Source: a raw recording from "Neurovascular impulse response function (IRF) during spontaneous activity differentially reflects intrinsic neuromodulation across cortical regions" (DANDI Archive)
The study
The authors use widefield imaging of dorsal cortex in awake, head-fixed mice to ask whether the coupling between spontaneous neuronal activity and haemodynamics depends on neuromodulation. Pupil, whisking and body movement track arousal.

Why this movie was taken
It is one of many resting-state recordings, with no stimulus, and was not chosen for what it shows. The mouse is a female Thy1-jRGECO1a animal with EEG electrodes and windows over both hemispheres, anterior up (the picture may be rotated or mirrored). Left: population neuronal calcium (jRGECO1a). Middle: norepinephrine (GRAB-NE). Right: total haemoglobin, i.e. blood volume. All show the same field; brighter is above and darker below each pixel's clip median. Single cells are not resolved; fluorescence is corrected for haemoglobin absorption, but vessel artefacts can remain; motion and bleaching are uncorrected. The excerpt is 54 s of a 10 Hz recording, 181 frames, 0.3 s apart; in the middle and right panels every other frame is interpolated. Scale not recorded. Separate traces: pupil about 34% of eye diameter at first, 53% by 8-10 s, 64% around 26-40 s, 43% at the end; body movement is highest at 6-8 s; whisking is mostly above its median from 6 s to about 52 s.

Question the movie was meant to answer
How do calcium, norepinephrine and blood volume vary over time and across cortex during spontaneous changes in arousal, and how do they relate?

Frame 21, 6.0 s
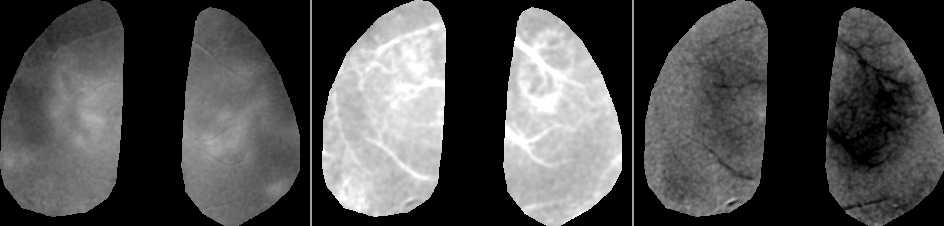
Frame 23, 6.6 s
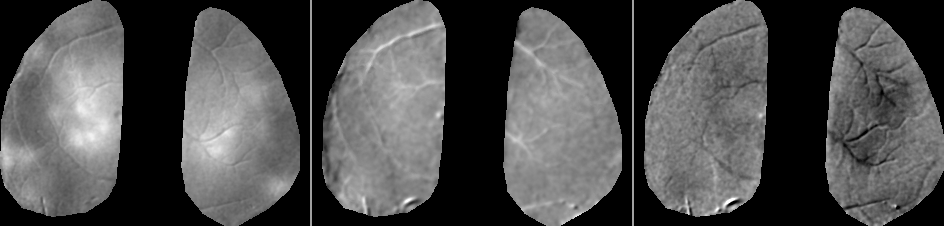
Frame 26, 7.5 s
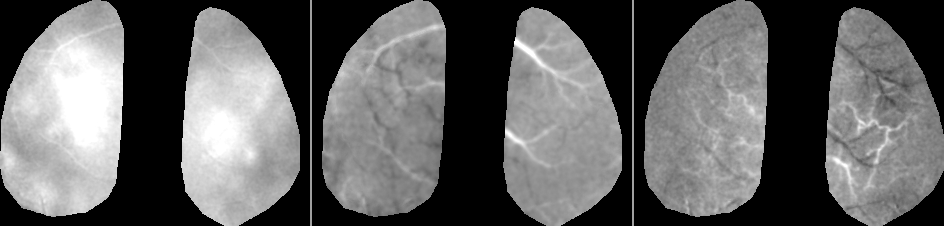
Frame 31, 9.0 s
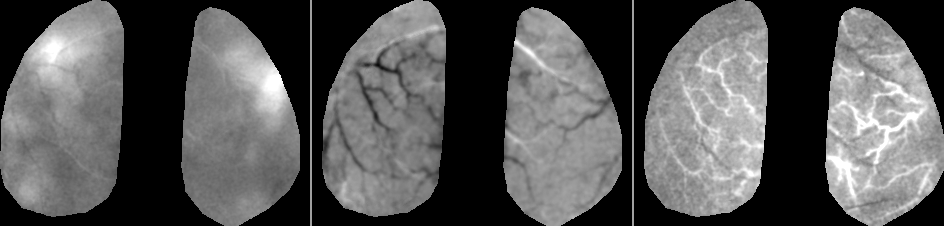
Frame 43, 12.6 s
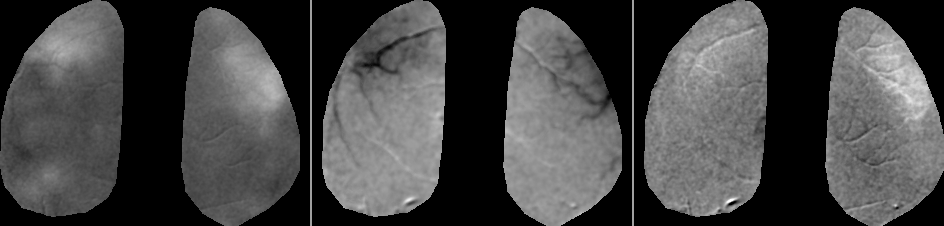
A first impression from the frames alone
Arteriolar filling starts in medial branches, reaches the lateral trunks later, then retreats from the medial branches first. Seen: at 7.5 s filling is confined to central and medial branches. By 9.0 s the whole tree is visible, including the lateral trunks. At 10.8 s the anterolateral trunks are strongest while medial branches fade, and at 12.3-12.6 s mainly trunks remain. In GRAB-NE the same order appears as darkening. Established: middle cerebral artery branches enter this cortex from the lateral side, so medial branches are partly downstream, and dilation can be conducted upstream along vessel walls. Inference: medial activation may have started a dilation that travelled back to the feeding trunks, which would help explain lateral supply that outlasts local calcium. The competing account is independent local drive, because anterolateral neurons also became active from 7.5 s. The notes describe regional timing but not a direction along the tree.

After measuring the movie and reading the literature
Artery filling order follows the brain activity
In one arousal event in one mouse, the inner branches of the front cortical arteries filled with blood up to a second before the outer feeding trunks, and nearby nerve-cell activity moved outward in the same order and largely accounts for the delay, so a signal travelling back along the vessels is not needed to explain it, though a small one is not excluded.

What could not be tested comes first: flow direction, vessel-wall conduction and noradrenergic constriction were not measured or manipulated. Everything below rests on one arousal event in one mouse, and none of five other movies shows the full sequence.

Seen: as the mouse began to move and its pupil widened, medial branches of the anterior arterial trees filled first and the lateral trunks followed. The trunk was later in six of six traced anterior paths, about three independent trees, by 0.2-1.0 s, and the delay survives an absolute threshold. Retreat was medial first in five of six. Posterior trees are inconsistent, and one branch apparently fed from the midline fills trunk-first. Medial to lateral describes this better than twig to trunk. The norepinephrine channel adds no independent support, because its dark branches mirror haemoglobin. Interpolation, clipping and median subtraction could blur the timing but would not create the order.

Inferred: upstream conduction is known biology (PMC7481125), but this movie does not support it as the main cause. Neural calcium moved the same way, medial cortex first and anterolateral cortex about 0.4-0.8 s later, and stayed active laterally. Outside the event, calcium beside the trunk fits trunk filling better than calcium beside the distal branches in six of six anterior paths; adding distal calcium beat a circular-shift null in none of six. A simulated upstream-driven trunk gave the opposite pattern in five of five anterior paths tested, so the comparison can detect the alternative there. When medial cortex was active at 29-34 s, medial vessels filled and trunks did not, in six of six.

Measurements against this reading: local fits over-predict the delay in six of six, and the predictions shift when a second dilation is left out. One kernel for the whole cortex is too fast laterally. Within the event, distal calcium fits the trunk slightly better in three of nine lateral-fed paths, and left trunks lag their own calcium more than their branches do. In a second run of the same mouse, lateral calcium rose without much trunk filling, so calcium alone is incomplete. The path-length effect after a calcium term is 0.32 s with an interval spanning zero, which excludes neither zero nor a useful contribution.

Verdict: the sequence is real in this event. Regional order of local activity, probably with slower lateral kinetics, is the best account; retrograde dilation is already published. The source paper could not be read, and the record's abstract does not mention filling direction.

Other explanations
1. Upstream-conducted dilation as main cause (about 8%; as an added contribution about 25%). For: direction suits lateral supply (anatomy inferred); trunks rise before surrounding tissue (R1 7.6 v 8.6 s; shape-dependent); in-event distal-calcium fits in L2, L3, R5. Against: no held-out gain from distal calcium in 5 of 6 and none beyond chance in 6 of 6, no spread at 29-34 s, R6 filling trunk-first. Path fraction after a kernel term: 0.32 s (bootstrap -0.34 to 0.95), all paths 0.03 s (-0.48 to 0.63): consistent with zero and with several tenths of a second.

2. Region- or calibre-dependent vascular kinetics (about 20% as main cause). For: tissue also rises later laterally (8.5-8.6 v 7.1-7.3 s); one kernel fails. Allowing a kernel per segment absorbs part of this into the local model, so the two are not cleanly separated.

3. Regional noradrenergic constriction: plausible contribution, untested because vessel GRAB carries haemoglobin.

4. Motion, clipping, interpolation or median subtraction (about 2%).

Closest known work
Nearest opened: PMC7481125 (passages). Awake mice, stimulus-induced retrograde dilation from arteriole to upstream pial artery, 1.15 mm/s by OCTA, about 1.6 mm/s for total haemoglobin. Same: branch-to-trunk order in total haemoglobin. Differs: evoked and focal; here spontaneous, with neural activity itself moving toward the trunk. Left as new: only that one spontaneous arousal event shows this order together with a matching calcium sequence.

PMC8270975 (opened, passages): single-whisker stimulation, anaesthetised and awake Thy1-GCaMP6 mice; cortical onsets vary across compartments without a stereotyped order, and calcium is widespread around upstream vessels. Same: local calcium around the vessel confounds a conduction reading. Differs: two-photon, single arbours.

Abstract only, not opened: PMC6286957 (gap junctions and pial dilation, anaesthetised rats), PMC7935492 (endothelial TRPA1 retrograde signals), PMC7556878 (locomotion drives arterial dilation).

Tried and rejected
- One cortex-wide gamma kernel: mean waveform r 0.92 but under-predicts the lateral delay.
- Exact delay prediction: rejected as evidence of precise timing because it over-predicts and shifts when 17-23 s is left out.
- GRAB darkening as confirmation: follows haemoglobin.
- Trunk leading its tissue as evidence for conduction: tissue rises in two steps, so half-rise is shape-dependent.
- Conduction speed in mm/s: scale unrecorded.
- Posterior trees for separating models: the simulated control fails there.
- Mutant-sensor mouse as a clean replicate: motion, vein shadowing, no calcium channel.
Cannot be run here: 10 Hz haemoglobin timing, vessel anatomy/flow direction, more events in full recordings, blocking conduction or noradrenaline.

